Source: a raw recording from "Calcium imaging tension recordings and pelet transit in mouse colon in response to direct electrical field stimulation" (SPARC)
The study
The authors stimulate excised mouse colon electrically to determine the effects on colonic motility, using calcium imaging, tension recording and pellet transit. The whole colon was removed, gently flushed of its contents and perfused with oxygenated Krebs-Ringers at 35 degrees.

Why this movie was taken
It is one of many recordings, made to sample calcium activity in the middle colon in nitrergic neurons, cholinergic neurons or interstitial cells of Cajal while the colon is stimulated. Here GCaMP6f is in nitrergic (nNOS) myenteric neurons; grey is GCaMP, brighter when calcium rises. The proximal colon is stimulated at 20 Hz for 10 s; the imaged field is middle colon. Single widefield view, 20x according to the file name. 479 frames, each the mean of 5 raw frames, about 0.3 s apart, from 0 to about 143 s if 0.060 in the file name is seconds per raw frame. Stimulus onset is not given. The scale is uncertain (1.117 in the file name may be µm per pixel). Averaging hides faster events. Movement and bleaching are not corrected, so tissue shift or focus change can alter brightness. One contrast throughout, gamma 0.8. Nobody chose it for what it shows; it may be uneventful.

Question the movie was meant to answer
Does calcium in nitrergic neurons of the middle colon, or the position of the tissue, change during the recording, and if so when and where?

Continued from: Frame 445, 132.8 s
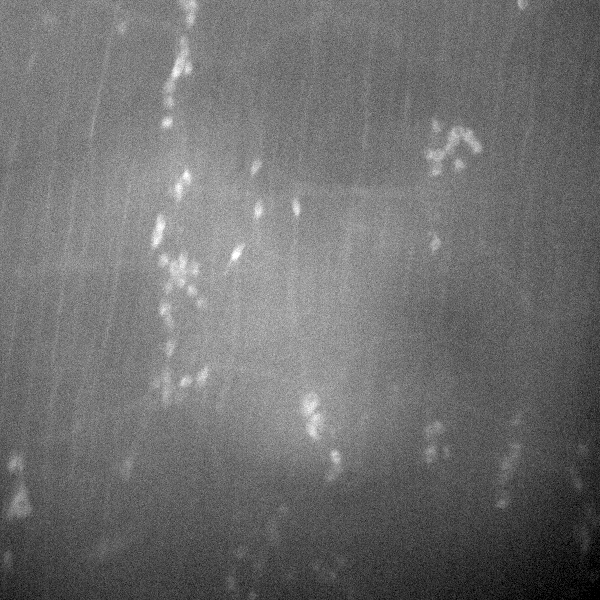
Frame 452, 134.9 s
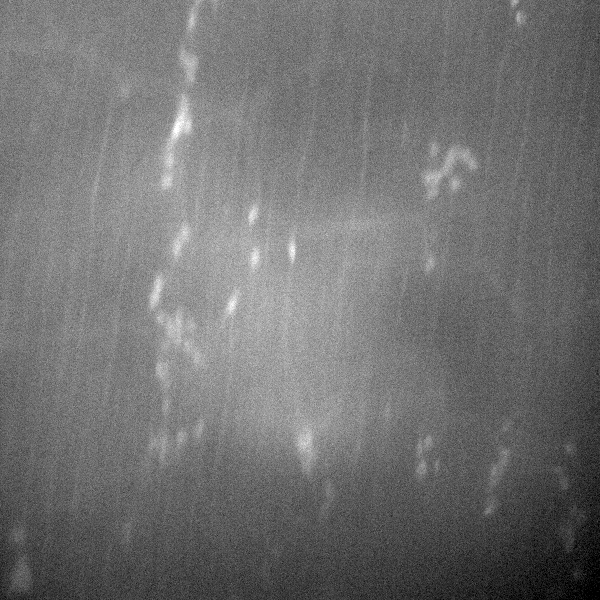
The muscle enters the return phase of another sawtooth cycle, still under way at 134.9 s. That is about 4 s after the last fully returned position at 130.7 s, consistent with the proposed 4.5–5 s rhythm. The chain slides back steadily until about 134.0 s, then roughly doubles its speed. Passive relaxation alone would more often slow down, so muscle elsewhere around the tube may be actively pulling the wall back, which qualifies the earlier contraction-then-relaxation reading.

The chain keeps its length and is carried. It again leads, accelerating slightly before the solitary neurons. Travel falls steadily across the plexus: the far ganglion moves about a third as far as the chain, and the neurons farthest beyond it hardly move along that axis, so the crossing bundle tilts.

The nitrergic neurons show no shared calcium rise. The main cluster blurs by 134.0 s, before the fastest motion, so defocus contributes. The crossing bundle emerges, and the ganglion beyond the chain's lower end fades, as on earlier returns.

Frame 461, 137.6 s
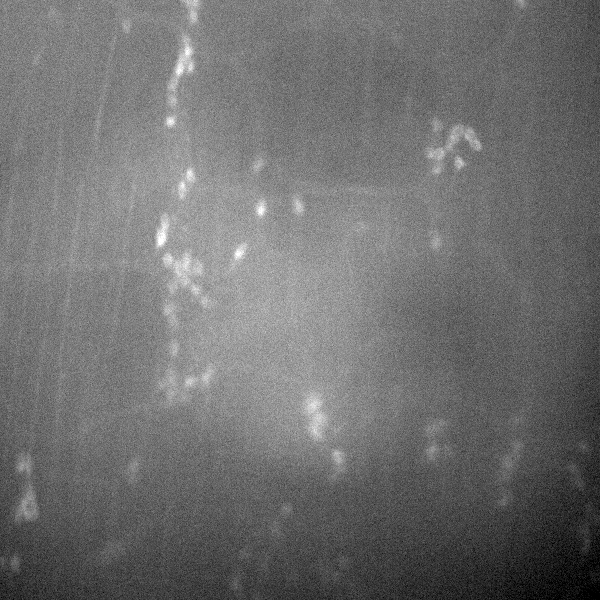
The muscle throws the plexus outward again, on time for the sawtooth rhythm. The return ends near 135.2 s, about 4.5 s after the previous one. The chain then streaks along its axis at 135.8 s, stalls by 136.7–137.0 s and has started back by 137.6 s. The outward stroke thus takes roughly half as long as the return, consistent with quick contraction and slower recovery, probably in circular muscle elsewhere around the tube, since spacing within the chain barely changes.

The strip under the chain leads at both turns: the far ganglion has hardly left its returned position while the chain streaks, and lingers outward as the chain turns back. It travels about 40% as far, swinging the crossing bundle by several degrees.

The nitrergic neurons show no shared calcium rise. Chain somata sharpen as motion stops, the ganglion beyond the chain's lower end brightens, and two solitary neurons dim, again following wall position. A faint strand beside the main cluster, probably a nerve bundle, emerges while the cluster stays steady, so focus explains it better than firing.

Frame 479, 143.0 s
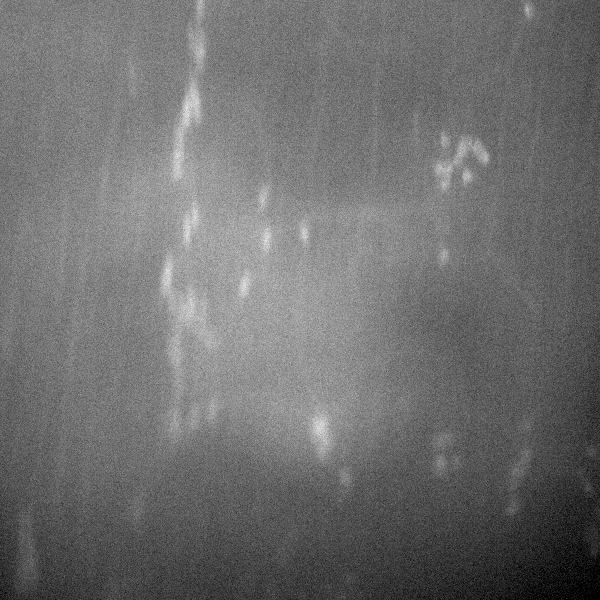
The muscle completes another cycle on time, but its stroke shapes are less fixed than the sawtooth reading implied. The chain slides back from 137.6 s, slowing toward 139.4 s, turns by about 140.3 s, roughly 5 s after the last turn, and is thrown outward by 141.2 s. It pauses until 142.1 s, then covers most of the return within a second, its somata streaking at 143.0 s. Slow recovery therefore isn't a constant feature, and quick returns favour active pull by muscle elsewhere around the tube over passive relaxation alone.

The far ganglion still lags: it keeps returning to 140.3 s and creeps outward while the chain pauses. It has barely followed the final stroke.

The nitrergic neurons show no shared calcium rise. The crossing bundle again emerges on return and fades outward. One far-ganglion soma brightens from about 139.4 s, peaks near 140.3 s and is fading by 141.5 s while its neighbours stay steady, the same neuron that flared near 72 and 108 s, so an individual calcium transient is likely. The recording thus ends with clear motility, sparse single-cell activity and no repeat of the collective nitrergic response of 37–48 s.

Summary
Nitrergic myenteric neurons lie between the two muscle layers. In other work, their firing raises calcium and releases nitric oxide, which relaxes muscle. Here they fired together once, and the wall went quiet with them. From the start until about 36 s, the muscle threw the plexus along the ganglion chain about every 4.5 s, probably through circular-muscle activity, while only single neurons flared. From about 36.5 s calcium rose across the chain, the other ganglia and the internodal bundles. It peaked near 38–39.5 s, declined unevenly and was gone by 49–50 s. The rhythmic movement was absent from about 38 to 50 s. From about 51 to 63 s, large drags along and across the chain carried the wall out of focus. Tissue along the chain's axis shortened by roughly 10–17% until about 56 s and began to lengthen near 58.6 s. By 65.8 s the somata were sharp again. The rhythm resumed at about 4.7 s per cycle, grew through the 80s and 90s, and continued to the end.

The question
Yes to both. Calcium rises collectively at about 36.5–48 s. About two thirds of the neurons that could be followed exceed their usual range at 37.5–39.5 s, many roughly doubling. The rise is not focus: neighbours in one sharp ganglion behave differently, and the bundles reach well beyond any level they show with wall position alone. Several cells reach the display limit, so their peaks are underestimates. Outside this window, single neurons brighten for 1–3 s (for example near 17, 20, 72, 108, 120 and 140 s). Blur could hide calcium changes at 51–63 s.

Position changes throughout except for slow drift at 38–50 s, and most strongly at 51–63 s. Stimulus onset is not marked. Two other nitrergic recordings and a cholinergic one brighten at 36–37 s, so the stimulus probably ran from about 36 to 46 s, and the neurons probably responded to it.

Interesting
1. The collective nitrergic response coincides with a still wall, and the largest movement follows once calcium has fallen. An interstitial-cell recording with the same protocol also goes still at about 38–49 s and moves abruptly at 50 s. Nitric oxide restraining muscle and interstitial cells, as in proximal mouse colon (PMC6416298), followed by a contraction on release, could produce this sequence; so could other descending inhibition and a contraction arriving from upstream. The sequence is well supported, its cause is not. Repeat with an nNOS inhibitor and log stimulus onset.

2. The 4.5–5 s rhythm runs before and after the response without visible nitrergic locking. Its rate, about 13 per minute, is near that of submucosal interstitial cells in mouse colon (PMC7806270), so it could be myogenic. The rhythm is certain; its origin is not, since brief spikes could be missed. Image interstitial cells alongside tension, then add tetrodotoxin to see whether the rhythm survives.

3. In the rhythmic strokes, the chain turned before or with the far ganglion, which moved less. Activity may spread along the colon, or the tube may twist. The lag is well supported, but its cause is not. Map displacement over a wider field with the colon's axis marked, alongside muscle calcium imaging.

